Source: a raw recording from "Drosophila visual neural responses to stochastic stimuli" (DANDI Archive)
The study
The authors image neurons of the motion-detection circuit in the optic lobe of living fruit flies during visual stimulation. They alter ion channel expression in single cell types to ask how the timing of excitatory and inhibitory inputs relates to the speed tuning of motion detection. Tm3 is one of the excitatory medulla inputs to T4, the direction-selective cells for light edges.

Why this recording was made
It is one of many, from control flies and flies with altered channels, made to measure the visual responses of single cell types. This female carries RNAi against the potassium channel slowpoke in Tm3; Tm3 axons are imaged with GCaMP6f (brighter when calcium rises). One grayscale panel. The clip runs 0 to 59.69 s, 195 frames, about 0.31 s apart, each averaging 4 raw frames, so faster changes are blurred. It is an excerpt (raw frames 8689-9468 of 11577); times assume 13 Hz, though a file header says 3 Hz. Stimulus content and times and the scale are not recorded. Contrast is fixed within this movie but set separately for each; frames are lightly smoothed, seem already motion-corrected (possible black margins or jumps), and may be rotated or mirrored. Horizontal stripes or uniform flicker are probably stray stimulus light.

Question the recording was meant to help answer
How does calcium in Tm3 axons vary over time during visual stimulation when slowpoke is targeted, compared with control flies?

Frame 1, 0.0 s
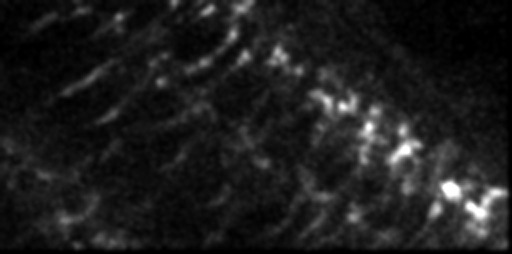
Tm3 neurons carry brightness-increment signals through the fly's medulla. In other work, the photoreceptor target L1 hyperpolarizes to light and releases less glutamate, which relieves inhibition of Tm3. Tm3 still responds to light when it alone lacks the glutamate-gated chloride channel, so other inhibitory routes, some using GABA, share this job [PMC6845231]. Tm3 then depolarizes, calcium enters its axon terminals, and they release acetylcholine onto T4 dendrites in medulla layer M10, before the axon continues to the lobula. T4 compares this excitation with differently timed inputs, so Tm3's kinetics matter for speed tuning. Slowpoke is a BK potassium channel opened by depolarization and calcium together. Its loss would be expected to weaken repolarization and perhaps prolong calcium responses, although compensation by other channels could change that outcome.

Here Tm3 swellings line up in an oblique band, probably the axon terminals in the proximal medulla. Tm3 arbors spread over several columns [PMC5435463], so a swelling need not stand for one column. Thin, dimmer, roughly parallel neurites lie to one side of the band and are likely Tm3 axon shafts crossing the plane. GCaMP6f is brightest in a few swellings near one end of the band, while neighbouring ones are dimmer. That unevenness could mean different calcium levels, but also different indicator expression or depth of focus, so one frame cannot say which terminals are responding to a stimulus.

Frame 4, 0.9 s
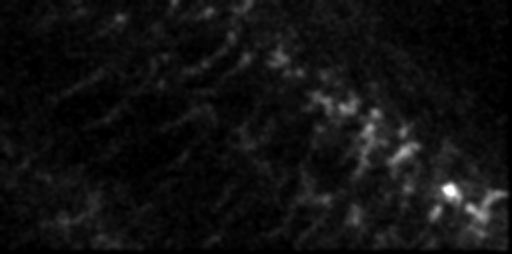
Calcium probably falls across the Tm3 population: GCaMP6f dims in nearly every terminal cluster along the band and in the shafts beside it. Several shafts are already fading by 0.3-0.6 s, whereas most terminals lose signal mainly between 0.6 and 0.9 s. The terminals lose more than the dark tissue around them, so the loss of a uniform haze of stray light cannot explain it all. One swelling stays very bright, but it is near the display limit, so its own drop may be hidden.

A fall shared by many columns would fit a broad darkening or the end of a bright stimulus: L1 releases more glutamate, Tm3 repolarizes, and pumps and exchangers clear its calcium. Thin shafts may clear sooner because they have more membrane per volume. A small focus shift could also dim the whole field, and the stimulus is unknown. Without a control, this decay cannot reveal an effect of slowpoke knockdown.

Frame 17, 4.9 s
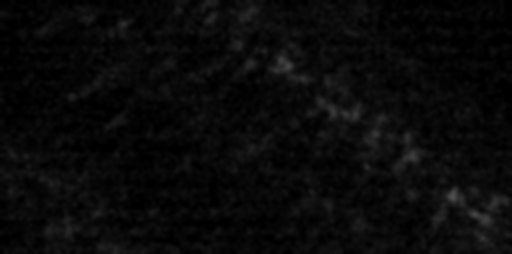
Calcium probably recovers across the Tm3 population, then falls abruptly in most terminals just before 3 s. GCaMP6f is back up by 1.2 s and stays high to 2.5 s, so the earlier dimming was a brief dip. Between 2.5 and 2.8 s most terminals lose more than half of their excess over the later low level, and by 3.7 s nearly all of it. The same terminals stay recognizable, which favours calcium loss over defocus.

A drop this steep is near GCaMP6f's decay of a few hundred milliseconds, as expected if excitation ends and pumps and exchangers clear calcium. The brightest swelling drains more slowly, still well above its neighbours at 3.4 s and close to them by 4.9 s. Much of its excess was therefore probably calcium rather than indicator expression alone; starting at the display limit exaggerates its delay.

Faint stripes, probably stimulus light, appear as the terminals fall and persist while they are low. The screen is therefore probably lit and steady rather than dark, and Tm3 may be losing a changing stimulus instead of light itself. Whether slowpoke loss slows any of this needs a control.

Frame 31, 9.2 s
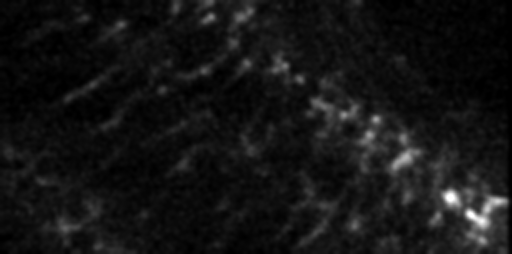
Calcium probably stays low in the Tm3 terminals for about three seconds, then enters abruptly across the population. GCaMP6f hardly changes from 4.9 to 7.7 s, then more than doubles along the band between 7.7 and 8.0 s, in shafts as well as terminals. It slips back at 8.6 s and climbs higher by 9.2 s. Tissue movement blurs the terminals at 7.7, 8.0 and 8.9 s, but they are bright while resolved at 8.3 s and were dim while resolved at 5.5 and 7.1 s, so refocusing cannot explain the rise.

The weak background light beyond the tissue also changes: it is steady and striped during the low phase, more than doubles at 8.0-8.3 s, and dims at 8.6 s when calcium slips back. That light is probably stimulus leaking into the detector, so Tm3 is probably responding to brightness increments, as relief of inhibition downstream of L1 would predict. The leak is too weak to account for the terminals' gain.

The recovery makes bleaching or lasting focus loss a poor explanation for the earlier fall. Terminals at one end of the band gain most, from stronger drive or more indicator. Whether slowpoke knockdown shapes this rise cannot be judged without controls.

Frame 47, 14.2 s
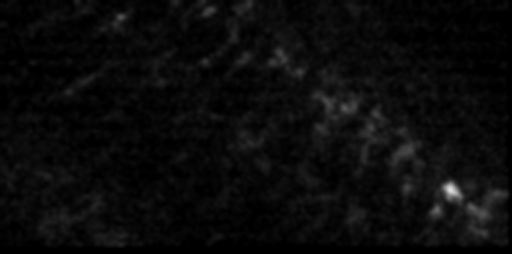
Calcium probably stays raised but uneven in the Tm3 population for about four seconds, then falls sharply. GCaMP6f peaks at 9.8 s, sags to 11.1 s and peaks again at 12.3-12.9 s in terminals and shafts. The background stimulus light is weak during much of the sag, at 10.5-10.8 s, and strong at 12.0-12.3 s, so these swings are probably responses to changing brightness. The elongated cluster beside the brightest group is among the terminals that gain most at 9.8-10.2 s.

The brain shifts around 12.6-13.5 s, blurring the terminals. Even so, the band loses about half its signal between 13.2 and 13.5 s and stays low when terminals are resolved again at 13.8-14.2 s, which favours a real calcium fall. It follows the return of steady, striped stimulus light at about 12.9 s. Loss of the changing input, then clearance by pumps and exchangers, would fit; darkness would not.

The brightest swelling outlasts its equally bright neighbours, so expression alone is a weaker explanation for its excess. It may be driven longer, clear calcium more slowly or sit better in focus. Whether slowpoke knockdown prolongs this plateau needs stimulus records and controls.

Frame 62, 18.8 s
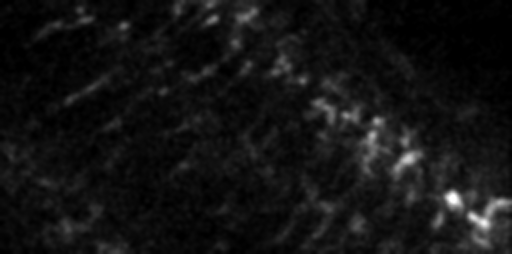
Calcium probably drains a little further from the Tm3 axons for about two seconds, mainly from the brightest swelling, then rises again across the population. GCaMP6f is lowest around 16.6-17.2 s, when that swelling has lost most of its excess over its neighbours, so high expression alone does not explain that excess. The same terminals are recognizable in the trough, so refocusing does not account for the rise.

The rise is stepped. Terminals brighten at 17.8 s, slip back at 18.2 s, then more than double by 18.8 s. The background stimulus light, steady and striped throughout the trough, loses its stripes at the first step, dims at 18.2 s and brightens strongly at 18.5 s. Tm3 calcium therefore seems to follow brightness changes within about a frame, as renewed relief of inhibition from L1 would predict.

This second broad low-to-high swing starts 9.8 s after the last. With light changing in step, a repeating stimulus is now likelier than slow spontaneous activity. Terminals toward the bright end gain most again, while those at the other end gain less, so drive, expression or focus differs between them. Slowpoke's role remains untested.

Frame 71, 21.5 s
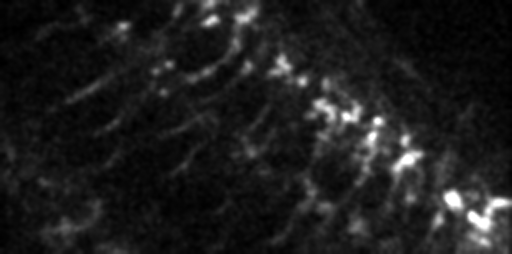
Calcium probably climbs to this high phase's peak in the Tm3 terminals, interrupted by brief real dips. GCaMP6f falls at 19.1 and 20.0 s, when the background stimulus light almost disappears, and jumps at 19.7 s, when that light is at its strongest. From 20.3 to 21.8 s the light stays fairly bright and the terminals build to a maximum at 21.5 s. Calcium following light this closely supports relief of inhibition when brightness rises, with renewed inhibition when it falls.

Tissue movement blurs the terminals at 19.7, 20.0 and 20.9 s and probably distorts single frames. It cannot explain the sequence, because the dip at 19.1 s comes while the terminals are sharp and the peak at 19.7 s comes while they are blurred.

Mid-band clusters gain strongly, and terminals toward the dimmer end now join, so their earlier weak change was not a fixed lack of response. The brightest swellings are near the display limit, hiding any further gain. Several shafts brighten with the terminals. Successive increments before full clearance could let calcium build up, and weakened BK repolarization could help sustain it, but only controls could show that.

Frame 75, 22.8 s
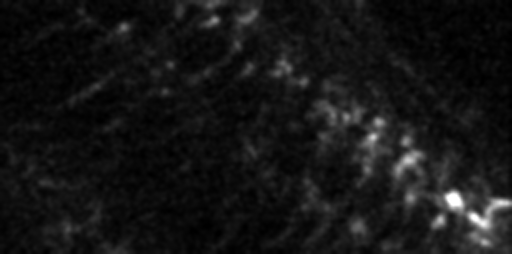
Calcium probably falls part of the way across the Tm3 population after its peak. GCaMP6f drops steadily from 21.5 to 22.8 s in the mid-band terminals, which lose roughly half of their signal, and in most shafts. Tissue movement blurs some terminals at 22.2 s, but the same clusters are recognizable and dimmer still at 22.5 and 22.8 s, so a calcium fall explains the trend better than a brief focus shift.

The background stimulus light weakens only modestly over this time and is not extinguished. The decline is therefore more likely reduced drive, or adaptation to light that has stayed bright, than restored inhibition in full darkness. Its slow pace would then report a waning input rather than the limit of calcium clearance.

Clusters nearer the bright end keep more signal, and the brightest swellings stay near the display limit, which may hide their early loss. They may be driven longer or start with more signal. Stripes in the background return at 22.8 s, so the stimulus may be changing just as this interval ends. Whether slowpoke knockdown slows clearance needs controls.

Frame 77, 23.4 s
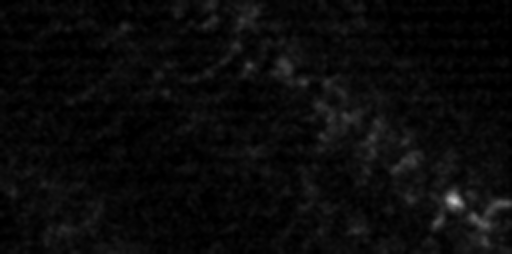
The Tm3 terminals probably complete most of this calcium fall quickly, and the terminals that held out at the bright end now join it. GCaMP6f drops steeply in the mid-band clusters and the bent cluster by 23.1 s, then more gently to 23.4 s. The brightest swelling comes off the display limit, so its decline is now visible; it loses calcium more slowly than the bent cluster and still outshines its neighbours.

The bent cluster and the hooked process keep their shapes and places as they dim, so calcium loss explains this better than tissue moving out of focus. A curved shaft by the band is still traceable at 23.4 s, so shafts do not always clear first.

The fall coincides with the stimulus light becoming steady and striped, at a brightness well above black. Tm3 probably loses the changing input that kept it excited, and pumps and exchangers then remove calcium. The drop within about 0.3 s is near GCaMP6f's usual decay, and about as steep as the falls just before 3 and 13.5 s, so clearance is not visibly sluggish in most terminals. This does not exclude a slowpoke effect, which needs controls.

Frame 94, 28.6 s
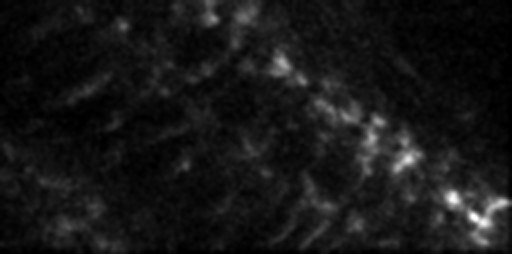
Calcium probably drains the rest of the way from the Tm3 terminals, stays low for almost four seconds, then rises steeply across the population. By 24.3 s the brightest swelling has lost most of its excess in GCaMP6f signal, and the band stays faint through 27.7 s. It begins to brighten at 28.0 s and has roughly tripled or more by 28.6 s, in terminals along the whole band and many shafts. The same clusters were resolved but dim at 25.8 and 27.7 s, so refocusing alone cannot explain the jump.

The background light fits an increment response. It is steady and striped through the low phase, dims at 27.7-28.0 s while calcium is still near its floor, then more than doubles at 28.3 s as the terminals climb. Relief of inhibition downstream of L1 as the screen brightens would let calcium enter many axons together.

This third sustained low-to-high swing starts about ten seconds after the last, strengthening the case for a periodic stimulus. It is smoother than the previous climb, which dark moments interrupted. The bent cluster comes close to the brightest swelling, so their ranking may not be fixed. Slowpoke's contribution still needs controls.

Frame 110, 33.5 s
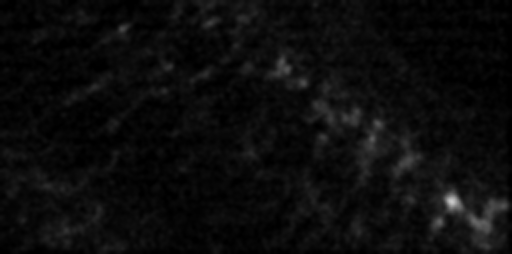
Calcium probably stays high in the Tm3 population for about four seconds, with peaks near 30.5 and 31.4 s, then falls sharply by 33.5 s. GCaMP6f rises strongly from 29.8 to 30.5 s in mid-band terminals and many shafts. The dip at 32.0 s partly reverses by 32.6 s. Terminals are no blurrier at 32.0 s than just before, so reduced drive is likelier than tissue movement, though the background light dims only slightly. At 32.6 s two neighbouring terminals toward the dimmer end outshine their 30.2 s level while mid-band clusters do not, so Tm3 cells may not be driven identically.

The final fall begins as the stimulus light turns steady and striped near 32.9 s. It takes about a second and spans all terminals, whose positions remain recognizable, so calcium clearance after a changing input ends fits best. The round swelling keeps more signal than the bent cluster that had rivalled it.

This fall again comes ten seconds after the last. Tm3 is probably excited during about five seconds of fluctuating light and quiet during about five seconds of steady light, rather than following light and dark. Slowpoke's effect on plateau or decay still needs controls.

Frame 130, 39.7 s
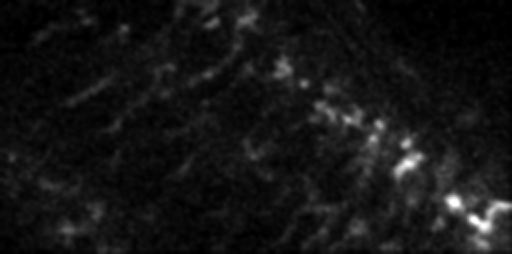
Calcium probably finishes draining from the Tm3 axons, stays low for about three seconds, then rises in two stages. GCaMP6f in the brightest swelling falls by 34.5 s and loses nearly all its remaining excess by 37.5 s. Terminals brighten modestly at 38.2 s, sink again by 38.8 s, then more than double in most of the band at 39.1 s. By 39.7 s the mid-band terminals and bright-end group are far brighter in the same places, so calcium entry explains the rise better than refocusing.

Striped, steady stimulus light fills the low phase and ends by 37.8 s. The background is almost black at 38.8 s, when the terminals sink, and bright at 39.1 s, when they jump. A brightness increment relieving inhibition of Tm3 would give this order. Quiet terminals in steady light and active ones in changing light also show that the low phase is not simply darkness.

The elongated cluster gains strongly, while the terminals at the dim end gain less, so drive, expression or focus still differs between Tm3 cells. This fourth sustained rise starts about ten seconds after the last. Slowpoke's role still needs controls.

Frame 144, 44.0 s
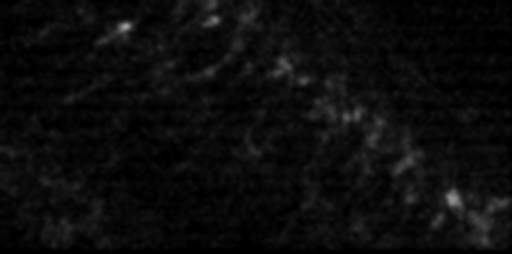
Calcium probably peaks across the Tm3 population at 40.0 s and again near 41 s, dips, recovers, then falls steeply. GCaMP6f stays strong in terminals and many shafts to 41.8 s, weakens throughout at 42.2-42.5 s, and brightens again at 43.1-43.4 s. By 44.0 s nearly the whole band has dimmed, including the brightest swelling.

The dip begins as the background stimulus light dims at 42.2 s. That light then climbs to a steady, striped level at 42.8-43.1 s, and the terminals recover as it does. The recovery is therefore probably an increment response to the screen returning from dim to steady, and the fall that follows shows that steady light does not hold Tm3 up.

The response is uneven: the round swelling, a small terminal toward the dim end and two swellings among the distant shafts brighten sharply, while the bent and elongated clusters stay well below their peaks. The distant swellings peak at 43.4 s, just after the mid-band, and remain relatively bright at 44.0 s. Different receptive fields or input timing could cause this, although a focus shift could also reveal those swellings. Whether slowpoke knockdown shapes this pattern still needs controls.

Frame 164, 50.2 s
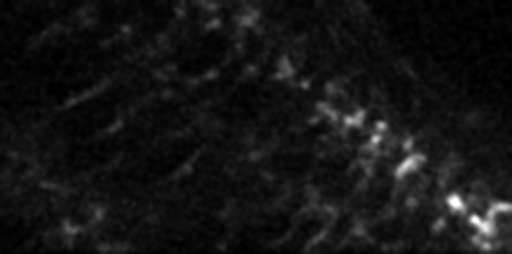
Calcium probably finishes draining from the Tm3 axons, stays low until 47.7 s, then rises across the population for a fifth time. GCaMP6f in the round swelling and the distant shaft swellings loses most of its excess by 44.9 s. Terminals brighten at 48.0 s, drop back at 48.3-48.6 s and climb strongly from 48.9 s, about ten seconds after the previous rise. Background stimulus light is steady and striped through the low phase, nearly vanishes at 48.3-48.6 s, and is bright from 48.9 s, so calcium again falls and rises with brightness.

The terminals do not climb in step. The elongated cluster reaches most of its 49.2 s level in the first step, whereas the bent cluster and round swelling gain most afterwards, and two mid-band terminals brighten further by 50.2 s as several shafts fade. Different receptive fields seeing different parts of a varying stimulus would fit, though slight focus changes could contribute.

The distant swelling that shone at 44.0 s stays faint in this high phase, so it was either driven at a different time or briefly in focus. Slowpoke's role still needs controls.

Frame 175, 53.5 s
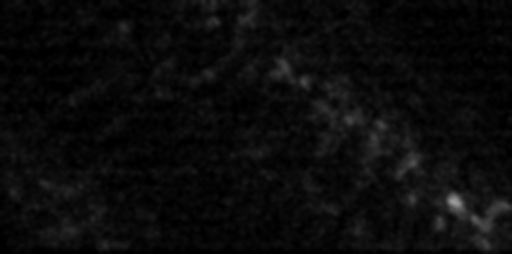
Calcium probably peaks across the Tm3 population near 50.5 s, dips, recovers, then falls within about a second. GCaMP6f dims in most terminals and many shafts at 51.1-51.4 s, returns by 52.0 s and is low by 53.5 s. The round swelling again keeps the most signal, while clusters stay recognizable as they fade, favouring calcium clearance over focus loss.

The dip comes while the background stimulus light is weak, and the recovery as it becomes bright again, with terminals as sharp as before. Renewed inhibition during dimming and its relief on brightening explain this better than movement. The recovery differs between terminals: the elongated cluster passes its 50.8 s level while the bent cluster only returns to its own, though it is near the display limit. At 43.4 s both stayed below their peaks, so the input to particular Tm3 cells may vary between cycles.

The final fall starts as steady striped light returns near 52.9 s. As in earlier cycles, Tm3 calcium drops in light that is lit but unchanging, so lost change rather than darkness probably ends the response. Slowpoke's effect still needs controls.

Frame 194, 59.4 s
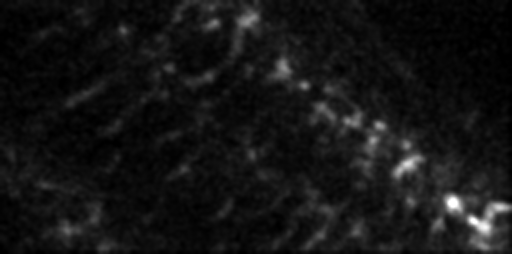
Calcium probably finishes draining from the Tm3 axons, stays low until about 57.2 s, then rises across the population for a sixth time. GCaMP6f in the round swelling loses most of its remaining excess by 55.4 s. Terminals and shafts brighten from 57.5 to 58.5 s, drop back at 58.8 s and become much brighter by 59.4 s, in the same places, so calcium entry explains this better than refocusing.

The spacing of about ten seconds again fits a periodic stimulus. Steady striped light marks the low phase and ends near 57.8 s. The background is dim at 58.8 s, when calcium drops back, and brighter again by 59.1-59.4 s, when it climbs, so the axons continue to follow brightness increments.

The round swelling and bent cluster lead, and the elongated cluster gains mostly after 58.5 s, the reverse of its early rise at 48.0 s. A fixed difference in expression cannot explain that switch; input that differs between Tm3 cells and between cycles could. Simple darkness does not explain low calcium here; stimulus records are needed to say what the screen showed. Slowpoke's effect remains untested without controls.

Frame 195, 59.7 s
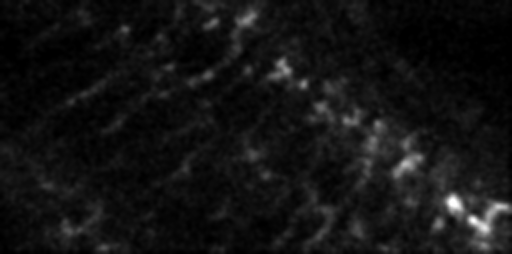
Calcium probably stays high across the Tm3 axons as the excerpt ends, early in the high phase that began near 57.8 s. GCaMP6f dims modestly in the elongated cluster and several mid-band terminals, while the round swelling and bent cluster remain near the display limit, where a small loss could be hidden. The background light also dims, so slightly weaker drive is possible, but several terminals change outline and the tissue has probably shifted slightly through the focal plane. One 0.3 s step this small does not show that clearance has begun or that these cells have lost input.

Across the minute, the Tm3 population repeatedly took up and cleared calcium every ten seconds, high in fluctuating light and low in steady light, with some differences between terminals. A stimulus alternating about five seconds of change with five seconds of steady screen is the likeliest driver, although its content is not recorded. Whether slowpoke knockdown changes the rise, plateau or decay needs stimulus timing and control flies.

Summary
From other work, light reduces L1's glutamate release, which helps relieve inhibition of Tm3, with GABA routes contributing [PMC6845231]. Tm3 then depolarizes, calcium enters its medulla terminals, and they excite T4. Here the Tm3 axons probably took up and cleared calcium together every ten seconds. GCaMP6f started high, fell just before 3 s, and rose again from 8.0, 17.8, 28.0, 38.2, 48.0 and 57.5 s. Further falls began near 13, 23, 33, 43.5 and 53 s. Terminals stayed recognizable while dim and low levels did not decline over the minute, so bleaching or lasting focus loss cannot explain the cycle.

Faint background light, probably leaking from the stimulus, explains much of it. For about five seconds it is steady and striped, and calcium is low; for the next five it fluctuates, and calcium is high. Within high phases calcium tends to rise when this light brightens and fall when it dims, within a frame. Tm3 is therefore probably driven by brightness changes, such as a stochastic stimulus, and quiet under a steady screen. Terminals did not always rise and fall in step.

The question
The movie answers this partly. It shows calcium about 2.5 times higher on average along the band in fluctuating than in steady light. In most terminals much of each fall takes under a second (2.5-2.8, 13.2-13.5 and 22.8-23.1 s are steepest), near GCaMP6f's usual decay, so no general slowing of clearance is evident.

Compared with other flies, the picture is suggestive. Excerpts from two more slowpoke-knockdown flies show the same alternation, with calcium about 1.6 and 2.8 times higher in the median terminal during fluctuating light, against 3.2 here. Two control excerpts show little or none (0.9 and 1.0), although their background light also alternates every ten seconds, weakly in one. Control terminals also vary less together. Knockdown may make Tm3 respond more strongly or more uniformly, but two controls, unknown stimuli, different imaging planes and no check of the knockdown cannot establish that. Averaging blurs fast kinetics. Five-second blocks at 13 Hz are a plausible design; a true 3 Hz rate would make every interval over four times longer.

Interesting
Tm3 calcium dips briefly within high phases, for example at 19.1, 42.2-42.5, 48.3 and 51.1-51.4 s, when background light is weak, and recovers as it brightens. I am fairly confident these are mostly stimulus responses, less so for 32.0 s, where light dims little. Stimulus records and finer time resolution would give the response filter and its delay.

A swelling among the distant shafts flares at 43.1-44.0 s, just after the mid-band peak and as the light returns to steady, but not in the other cycles. It may see another part of the screen or be another Tm3 compartment. Confidence is low, since focus could differ. Volumetric imaging with receptive-field mapping would help.

The round swelling takes about 1.0-2.3 s to lose four fifths of its signal, against roughly 0.3-1.1 s for the bent and elongated clusters. It may receive longer input or clear calcium more slowly. Confidence is moderate for the difference, low for the cause, because display saturation exaggerates it. Raw intensities after uniform flashes, compared between terminals and with control flies, would test it.

